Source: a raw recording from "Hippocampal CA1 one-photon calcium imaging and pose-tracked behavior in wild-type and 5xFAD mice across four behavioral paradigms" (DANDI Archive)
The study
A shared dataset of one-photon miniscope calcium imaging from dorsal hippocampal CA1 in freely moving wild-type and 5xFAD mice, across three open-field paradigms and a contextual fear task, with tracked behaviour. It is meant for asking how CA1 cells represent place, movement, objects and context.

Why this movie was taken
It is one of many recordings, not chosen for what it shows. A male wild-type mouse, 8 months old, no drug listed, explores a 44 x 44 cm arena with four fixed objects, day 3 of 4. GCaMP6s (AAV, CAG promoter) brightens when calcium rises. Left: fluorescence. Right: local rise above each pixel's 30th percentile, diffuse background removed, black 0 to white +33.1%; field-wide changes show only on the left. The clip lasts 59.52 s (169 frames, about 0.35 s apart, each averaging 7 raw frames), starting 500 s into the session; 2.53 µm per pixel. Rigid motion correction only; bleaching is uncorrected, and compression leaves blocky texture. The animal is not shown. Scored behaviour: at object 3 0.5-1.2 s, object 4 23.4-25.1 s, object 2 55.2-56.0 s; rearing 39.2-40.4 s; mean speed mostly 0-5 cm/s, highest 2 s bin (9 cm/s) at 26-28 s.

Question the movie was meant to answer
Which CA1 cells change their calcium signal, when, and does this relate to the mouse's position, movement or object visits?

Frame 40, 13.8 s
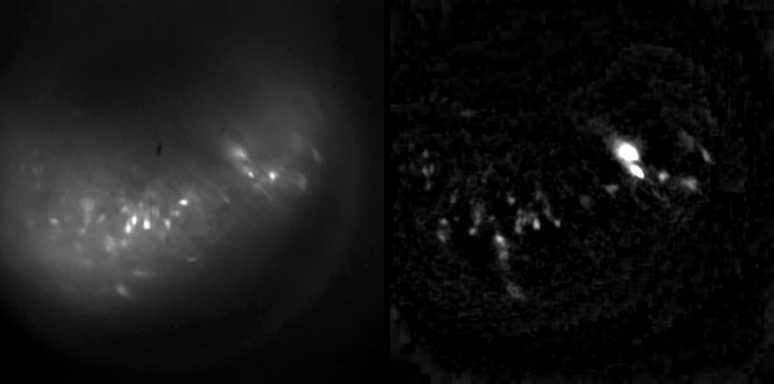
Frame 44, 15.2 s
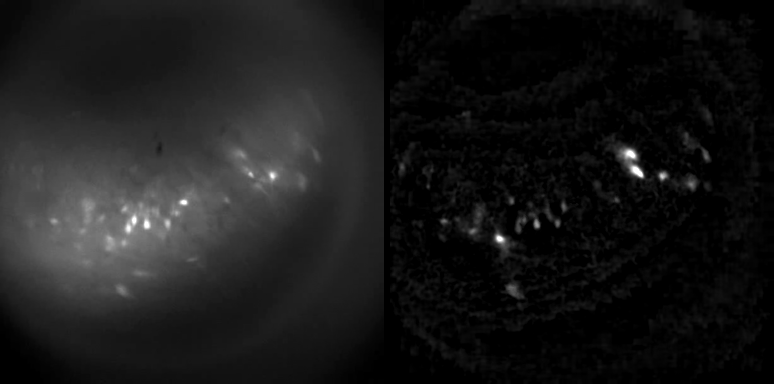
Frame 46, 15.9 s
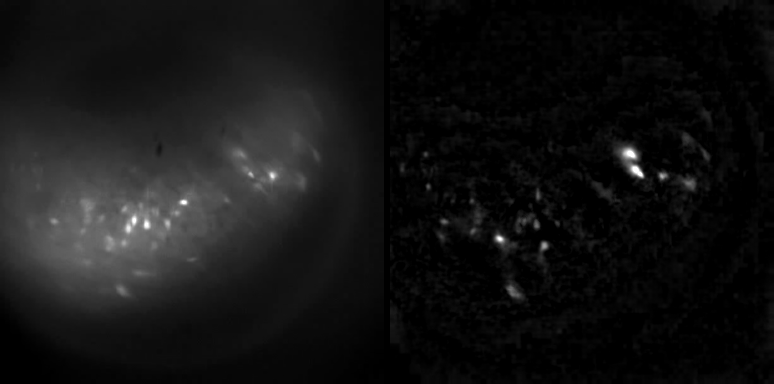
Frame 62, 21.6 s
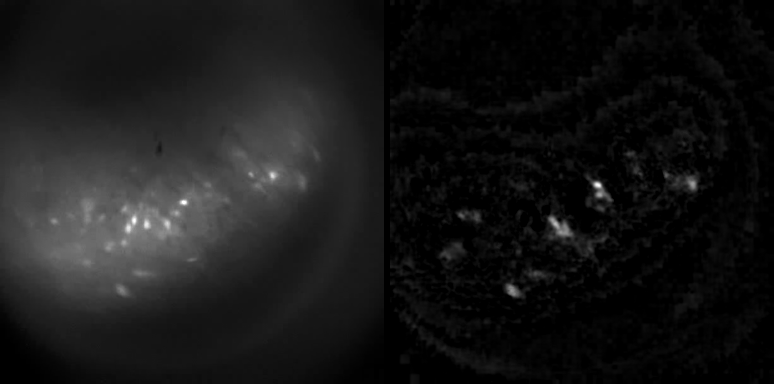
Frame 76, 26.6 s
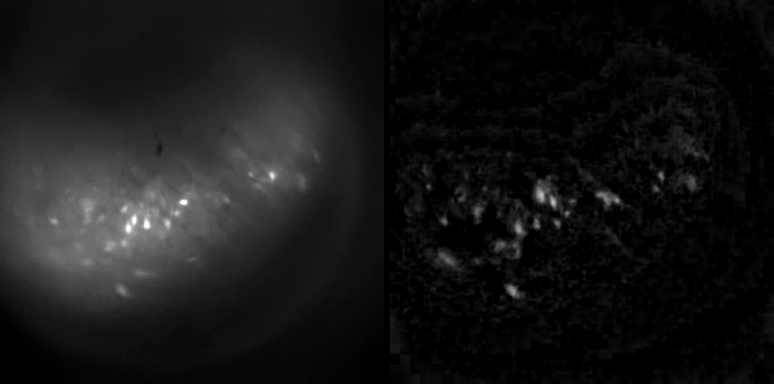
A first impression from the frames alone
Two bodies below the band take turns holding calcium for about 20 s each. The lowest profile is raised from about 13.8 s, stays nearly steady while the band's cells turn over, is weak by 32.2 s and is absent at 35.4 s. The second profile then begins near 39 s, climbs to about 53 s and is still raised at 59.5 s. Both are faintly visible in raw fluorescence from the start, so they are resident bodies with some resting signal. Episodes this long are unlike the 1-4 s events of most band cells, and the two barely overlap. The CAG promoter permits glia and interneurons. Slow astrocyte calcium, tonic interneuron firing, or neurons with poorly controlled calcium could all do this (inference). The earlier notes treated each alone. One alternation may be chance.

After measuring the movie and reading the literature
Two slow cell brightenings without proven turn-taking
Two small bodies in one mouse's hippocampus each brightened slowly for over ten seconds, but the first was still about half bright while the second rose, so the apparent turn-taking depends on how the display sets its zero and rests on a single episode in each.

The alternation claim rests on one succession between two bodies in one minute. The tests it most needs, whole-session traces and cell markers, could not be run.

Two elongated bodies below the bright band do brighten slowly. In raw fluorescence body A climbs from 29 to 66 units over 20 s and holds to 30 s; body B stays near 35 until 37 s, reaches 91 at 52 s and falls to 65. Widths at half height are 20 s and 12-13 s, against a movie median of 2.8 s.

Optics are an unlikely cause. Fitted sizes barely change, and a third body between them shows no ramp. Against this, an image-sharpness index correlates about -0.4 with both bodies, x-shift -0.36 with B (shifts are at most 0.1 px), and field brightness -0.36 with A. Fitted centres also wander, by 1.5 px in the third body. Cell activity itself can move the sharpness index (inference).

The turn-taking is where processing matters. The right panel sets each pixel's 30th percentile to black. A is bright for so much of the clip that this zero sits far above its starting level (38 against 25). With that zero, A overlaps only 3% of B's half-height time; with a 10th-percentile zero 45%; with the first three seconds as zero 80%. A still holds 47% of its rise when reported absent, and 57% while B is active. Excerpting adds to this: A was already rising when the clip began and B is cut off at its end. Averaging seven raw frames could hide fast transients.

Correlation is -0.02 overall, -0.41 from 14 s and +0.41 from 36 s. The middle value favours alternation, yet 19% of slow pairs in this field are at least as negative, and in the other movies 14-54% of slow pairs never overlap at half height. The peaks do lie 33 s apart.

Slow episodes are widespread: 31 of 498 bodies, in all five other mice, though some may be drift or merged events. Smooth ones like these are fewer: 6 of 498, in two of five mice, and 3 of 61 here. That counts against calling them wholly ordinary.

Cell type and cause are untested. Sustained neuronal firing is my default, although only one and two clear steps were found; disturbed calcium handling or glia remain possible. Speed is no guide. The nearest paper opened, PMC11265795, describes travelling microwaves, which this does not resemble. No source paper was found, and the record is silent.

Verdict: slow brightenings real, non-overlap largely a display effect, interest low.

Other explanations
1. Focus, motion or frame artefact making the slow rises (about 5%). Against: widths nearly constant while amplitude changes about 2.2-2.6-fold (A 4.6-5.2 x 2.9-3.2 px; B 3.5-3.8 x 1.3-1.5 px in clean windows); body C (142,273), between them, shows no ramp, 32-38 from 2.8 s; shift estimates <=0.1 px, no saturation in A or B. For or cautionary: sharpness index correlates -0.41 (A) and -0.39 (B), x-shift -0.36 with B, field brightness -0.36 with A; C starts at 41 and its fitted centre wanders 1.5 px; A's wanders 0.9 px when the neighbour is active.
2. True reciprocal coupling (about 3%): one succession only, positive correlation from 36 s.
Cell type, all untested, given real signal and summing to 100%: neuron or interneuron with sustained firing about 60%; neuron with indicator-disturbed calcium handling about 20%; astrocyte or other non-neuronal cell about 15%; other about 5%. Sustained firing: some slow bodies elsewhere have stepped plateaus, but A and B show only 1 and 2 threshold steps, which speaks against it unless averaging hid them. Glia: smooth ramps and a ubiquitous promoter fit; no marker. Speed: r = -0.26 (A) and 0.05 (B), 30 bins, so no support for movement drive.

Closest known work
Nearest opened, PMC11265795 (passages read): Ca2+ microwaves lasting dozens of seconds after AAV-synapsin indicator expression in CA1; authors do not exclude other promoters. Same: CA1, viral GCaMP6, slow timescale. Differs: travelling fronts through neighbouring cells; here C, between A and B, does not ramp.
PMC8775446 (passages read): CA1 miniscope imaging with AAV-DJ-CAG-GCaMP6s; event model of fast rise and slow decay. Same: vector, region, method. Differs: passages read do not describe slow ramps.
PMC6428725 (passages read): oriens/alveus interneuron calcium by locomotion state. Same: possible cell class. Differs: no matching ramp in passages read.
PMC10781645 (not opened; abstract opening seen): ultraslow oscillations in entorhinal cortex. Same: timescale. Differs: region and population sequences.
PMC5904127, PMC9699699 (not opened; abstracts seen): GCaMP side-effects on calcium signalling; bear on one rival.
Left as new: only individual smooth 10-20 s ramps in single CA1-field bodies; I found no paper describing these, in ten searches, which is weak evidence of absence.

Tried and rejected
Alternation: tested by correlation, circular shifts, slow pairs here and in five movies, and three choices of zero; not established. The shift test is weak because each body has about one episode. Focus and motion: unlikely, with the contrary correlations listed under rivals. Speed: no useful relation. 'Slow units are all alike': rejected by a check, since most slow units elsewhere have larger steps. Some slow rises in other movies take 20-34 s and may be drift or several merged events, so 31/498 is an upper estimate. The peak finder missed B because a bright neighbour took the peak, so B was added by hand; its rate comparison is therefore post hoc. Earlier draft errors corrected here: position stability was overstated, and slow rises were called ordinary without separating smooth from stepped ones. Last search refused for quota.

